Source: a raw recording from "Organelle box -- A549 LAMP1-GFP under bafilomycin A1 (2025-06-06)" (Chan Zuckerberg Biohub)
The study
Live, uninfected A549 human lung adenocarcinoma cells, endogenously GFP-tagged at LAMP1 (a lysosome marker), were given bafilomycin A1 (5 or 50 nM), which blocks lysosomal acidification, or the vehicle DMSO, about 3 h or 20 h before imaging. There are nine fields per condition; fields of one well may overlap and are not independent replicates.

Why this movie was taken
It is one field of the vehicle control (DMSO, well 04, no bafilomycin), for comparison with the drug-treated wells. Top left, LAMP1-GFP; top right, one brightfield plane; bottom left, nuclear stain; bottom right, merge (GFP green, nuclei magenta). Only 4 frames, at 3, 4.65, 5.65 and 6.65 h after treatment, so cells can move, divide or detach unseen between frames. Spinning-disk confocal; 0.349 µm per pixel. GFP is a maximum projection that may not span the cells' whole depth. Fluorescence is reduced in size, with gamma 0.7 and fixed contrast; the brightest parts can saturate. Bleaching, drift and focus are not corrected. The field was not chosen for what it shows and may be uneventful.

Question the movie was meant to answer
What do the amount, distribution and appearance of LAMP1-GFP, and the cells and nuclei, look like over these hours with vehicle alone, and does anything change?

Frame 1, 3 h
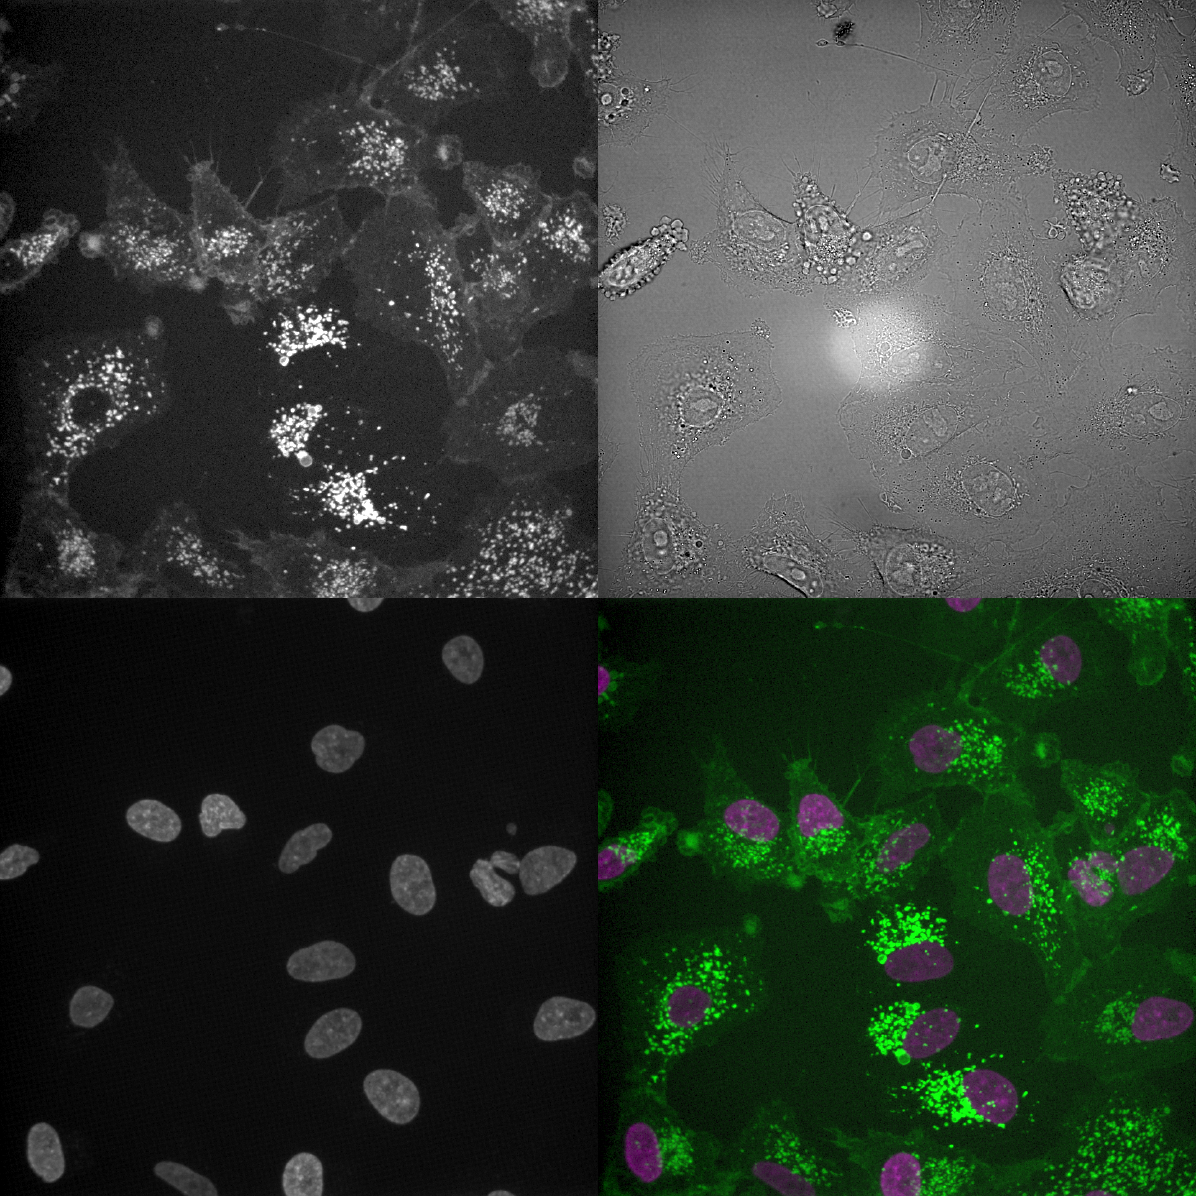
These A549 cells carry GFP on LAMP1, a heavily glycosylated protein of the late endosome and lysosome membrane. In working lysosomes, the V-ATPase pumps in protons so that hydrolases can digest endocytic and autophagic cargo, while motors on microtubules set each organelle's position. Bafilomycin blocks that pump; these cells received only DMSO, so they show how the lysosomes look and vary without the block. LAMP1 reports lysosomal membrane, not acidity.

At 3 h most cells hold many separate LAMP1 puncta gathered beside one face of the nucleus, probably around the microtubule-organizing centre, with fewer toward the edge. Two large cells differ: one rings its nucleus with puncta, and another, at the lower right margin, scatters them through its cytoplasm. Fainter LAMP1 outlines cell bodies and thin protrusions, consistent with a small pool at the plasma membrane. Three neighbouring cells have far brighter puncta but little visible surface signal, and two show a larger ring-like compartment, about 4 µm across in the middle cell and matched by a vacuole in brightfield; differences in expression, lysosome load or cell state could explain this.

Most nuclei are smooth, oval and in interphase, and most cells are flat and spread. A few are contracted and blebbed in brightfield. On the right, a rounded cell has a lobed or split nucleus, and the blebbed cell touching it holds only a small DNA body, with no visible full-sized nucleus. Stress or early death is possible, so even vehicle cells are not uniformly healthy.

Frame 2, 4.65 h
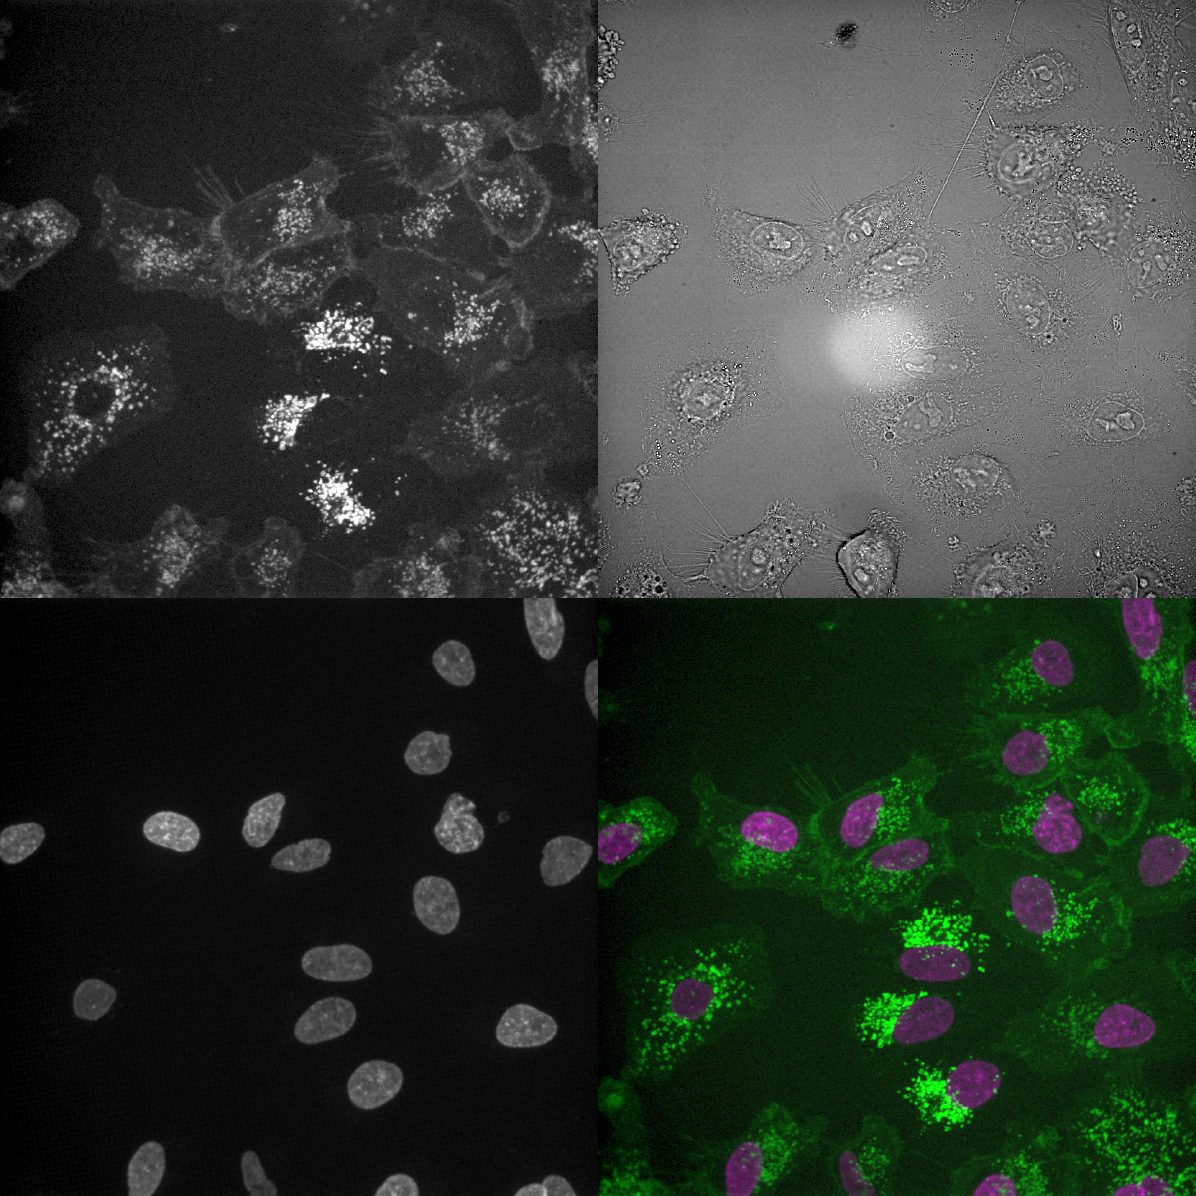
The vehicle cells keep a largely stable lysosome layout while they crawl and change shape. The large cell still rings its nucleus with LAMP1 puncta, and the bright trio keeps juxtanuclear clusters. The lowest of these has fewer outlying puncta; inward transport could explain this, but so could organelles leaving the imaged depth. The middle bright cell keeps its LAMP1-rimmed vacuole, now about 3 µm across and pressed against the cluster, so this is a lasting compartment. The upper cell's vacuole also remains in brightfield, though its LAMP1 rim is now hard to separate from the crowded puncta.

Motility is brisk but uneven: nuclei moved a median of about 9 µm in 1.65 h, while an upper cell and three cells along the lower edge travelled about 25-35 µm in the same direction. The upper cell has joined the right-hand group, with fine processes, probably retraction fibres, on the side it left. The blebbed cell in the central trio of the upper group has apparently respread: its nucleus is smoother and elongated, and its edge bears thin protrusions. That argues against death there; it may have been recovering from transient contraction or a recent division.

The lobed nucleus at right persists in a flatter cell, and its blebbed neighbour still holds the small DNA body and LAMP1 puncta but no visible full-sized nucleus. A very faint DNA-stained strand runs from the body toward the lobed nucleus. In other work such chromatin bridges join daughter nuclei after faulty segregation [PMC10131833], so a grossly unequal division before imaging is a plausible origin, although none was seen.

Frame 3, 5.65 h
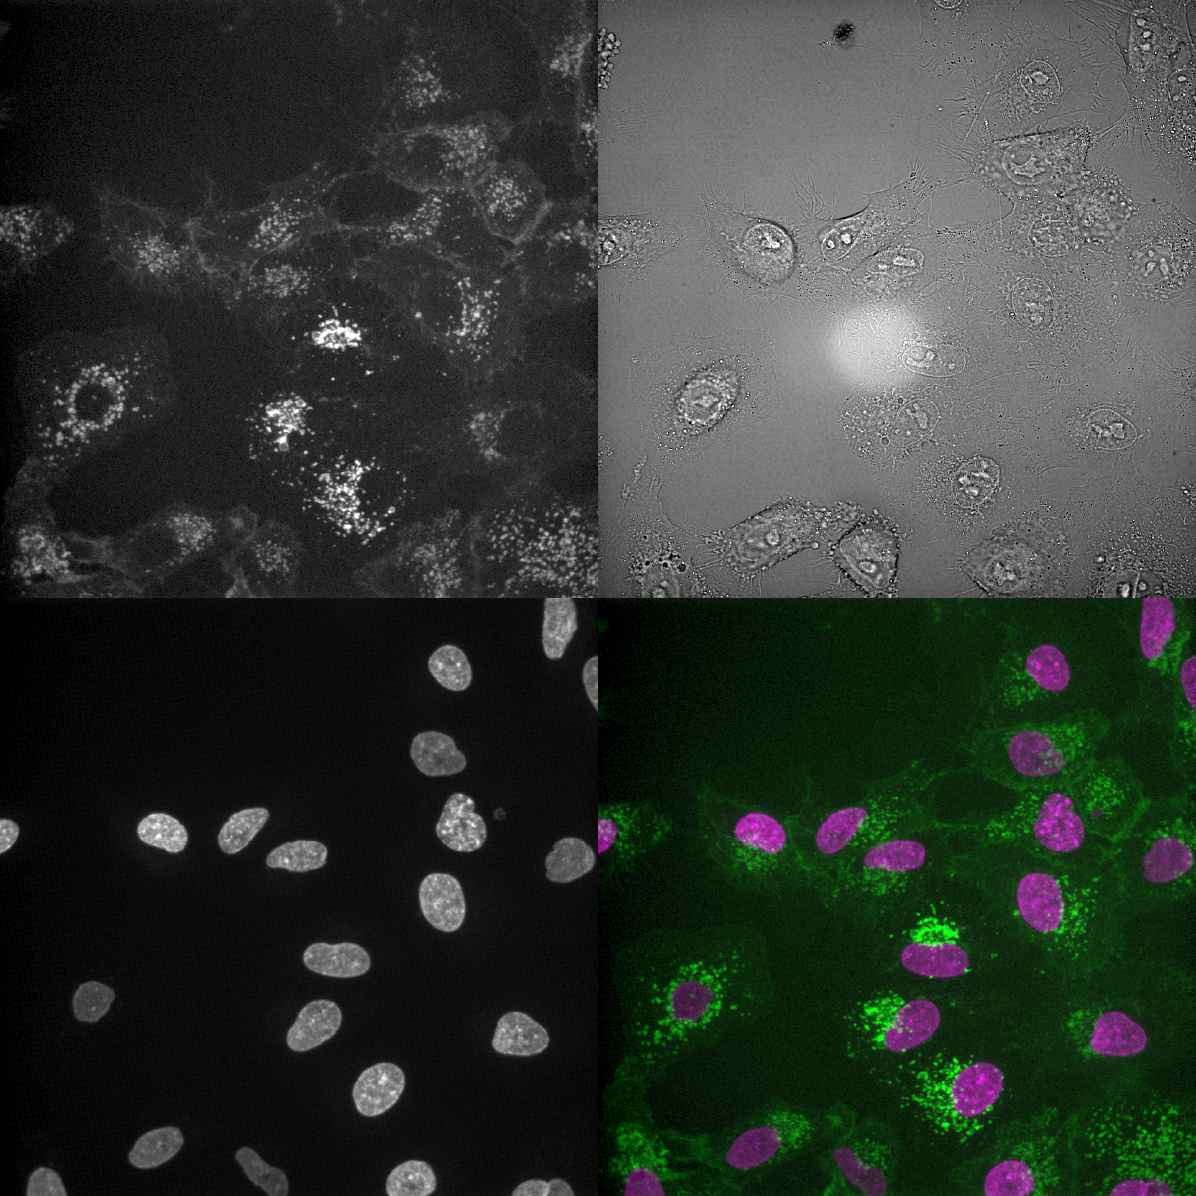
Lysosome positioning in the vehicle cells is proving dynamic, with most of the closely followed cells drawing LAMP1 inward and one sending it outward. In the uppermost cell of the bright trio, the puncta have drawn into a compact cluster around a dark centre beside the nucleus. The middle bright cell's puncta also lie closer to its nucleus, and in the large ringed cell the share of punctate area beyond 15 µm from the nuclear centre has fallen from about 40% to 27%. In the lowest bright cell they have instead spread outward, some reaching the nucleus's far side, reversing the earlier loss of outlying puncta. Dynein probably dominates in the first three and kinesin-driven outward transport in the last, though changes in cell shape could also move puncta. The LAMP1-rimmed vacuole persists in the middle cell.

The cells have also become much less motile: nuclei moved a median of about 3 µm in this hour, against 5-6 µm per hour before. Many fine fibres now line cell margins and lie where thin lamellae had been, so cells are probably pulling in their spread edges. The blebbed cell at the left edge has flattened, while the leftmost cell of the upper group has pulled in around its nucleus, leaving a thin process. Two other fields of this well and one bafilomycin field slow similarly, so neither the slowing nor its cause is specific to this field. Light stress is one possibility, since blue light alters motility in another cell line [PMC8718804].

LAMP1-GFP is dimmer almost everywhere, surface outlines included, as in the drug-treated field; bleaching or focus could explain this, so it is not evidence of lysosome loss. Nuclear stain rises unevenly, nearly unchanged in some nuclei and about doubled in others, which points to cell-to-cell differences in dye uptake or retention. The lobed nucleus and small DNA body persist, arguing against rapid death, and no mitosis is visible.

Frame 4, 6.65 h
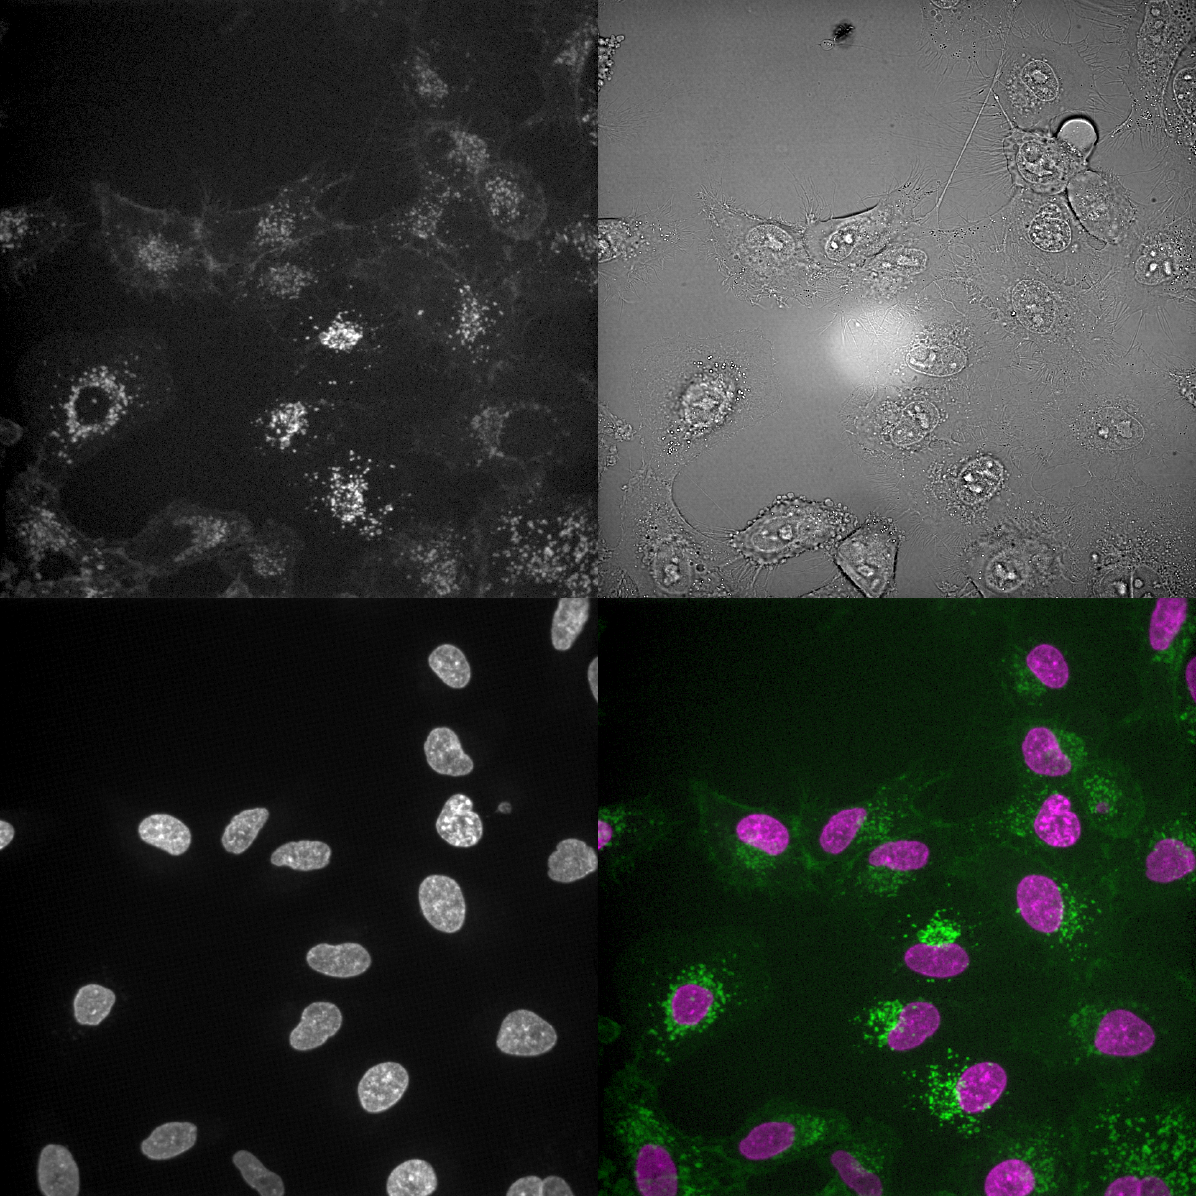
The vehicle cells now barely travel, with nuclei moving a median of about 1 µm in this hour, but they keep changing shape by local adhesion and contraction. In the upper-right group, the cell with an indented nucleus has pulled in its spread edge, probably through actomyosin contraction, leaving many fine retraction fibres. A smooth dome beside it has no evident DNA or LAMP1 puncta; it may be a large bleb, though an adhering body is possible. Its neighbour, holding the small DNA body, has lost most of its blebs and now has a sharp, rounded border but retains LAMP1 puncta. A short DNA-stained fragment lies between that body and the lobed nucleus, in keeping with the earlier strand. The lobed nucleus looks more compact and clumped, so stress is plausible, but none of these cells has visibly fragmented or detached.

Conversely, the contracted leftmost cell of the upper group has respread, showing its retraction was reversible. The large cell's perinuclear LAMP1 ring has tightened further, leaving about 18% of its punctate area beyond 15 µm from the nuclear centre, and the upper and middle bright cells also remain compact. The lowest bright cell has fewer clear far-side puncta, but its lysosomes are still spread more widely than at 4.65 h, so its outward shift has at most partly reversed.

LAMP1-GFP dims further across the field, again possibly from bleaching or focus. Nuclear stain has more than doubled in the large ringed cell while many nuclei hardly changed, so dye loading still differs between cells. Over these four samples, the control shows variable positioning, an inward trend in three followed cells, and no general LAMP1 increase or lysosome swelling.

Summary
LAMP1 sits in late endosome and lysosome membranes. In other work, dynein pulls these organelles toward the cell centre and kinesins move them outward [PMC9452499]; the balance sets the layout seen here. At 3 h most vehicle cells held discrete puncta beside the nucleus, while one large cell ringed its nucleus with them and another scattered them. Three neighbours were far brighter, two of them with a larger ring-like compartment; the middle cell's LAMP1-rimmed vacuole, about 4 µm across at first and smaller later, remained through all four frames. Between 3 and 4.65 h several cells crawled 25-35 µm. Migration then slowed, from 5-6 µm per hour to about 3 and then 1 µm per hour, and fine retraction fibres appeared around many cells. By 5.65 h the upper and middle bright cells and the large ringed cell had drawn puncta inward, a trend that continued to 6.65 h, whereas the lowest bright cell dispersed its puncta and at most partly reversed this. Cells also contracted and respread: a blebbed central cell had flattened by 4.65 h, and an upper cell retracted by 6.65 h. LAMP1-GFP dimmed progressively while nuclear stain brightened unevenly. No mitosis was captured, and no followed cell visibly fragmented.

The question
The movie answers this partly. With vehicle alone, LAMP1-GFP stays in separate, mainly juxtanuclear puncta in all four frames, with large differences between cells and no general swelling or rise in LAMP1. Most nuclei remain smooth and in interphase, apart from one lobed nucleus and a small DNA body. Individual cells change lysosome spread (clearest at 5.65 and 6.65 h) and shape. The control is not a steady baseline: motility falls, margins retract and GFP dims. Two other fields of this well and one 50 nM bafilomycin field show the same dimming, nuclear-stain rise and slowing, so these changes are not drug effects. In a vehicle field of the 20 h group, dimming and a rise in nuclear stain were followed by rounding and blebbing of nearly all cells. Imaging or dye stress could link these, but neither was measured. The amount of LAMP1 cannot be judged: the GFP decline could be bleaching, focus or real loss, and the brightest puncta saturate. These fields cannot establish a bafilomycin effect, and LAMP1 does not report acidity.

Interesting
First, one upper-right cell holds only a small DNA body, with no full-sized nucleus visible, yet keeps LAMP1 puncta from 3 to 6.65 h. A faint DNA-stained strand toward the neighbouring lobed nucleus at 4.65 h, and a fragment in that gap at 6.65 h, make a chromatin bridge from an unequal division plausible. The persistence is fairly certain; the origin is still a guess. Earlier frequent imaging, with lamin and centrosome markers, would test it.

Second, the bright trio has intense puncta but little visible surface LAMP1. Another field of this well contains two similarly bright cells, so this is a recurring cell type or state. A related clone, altered LAMP1 trafficking or autofluorescent lysosomal material could explain it. The contrast is clear; the cause is unknown. LAMP1 antibody staining, with and without permeabilization, and spectral imaging would separate these.

Third, three of four followed cells drew lysosomes inward as migration slowed, while the lowest bright cell, under the same medium, moved them outward. In other work nutrient withdrawal drives lysosomes inward [PMC9452499], so a shared stress opposed by cell-specific motor balance or spreading is possible. I am fairly sure of the movement, much less of its cause. Minute-scale three-dimensional imaging at low and high light dose, with a microtubule marker and dynein or kinesin-1 inhibition, would test it.

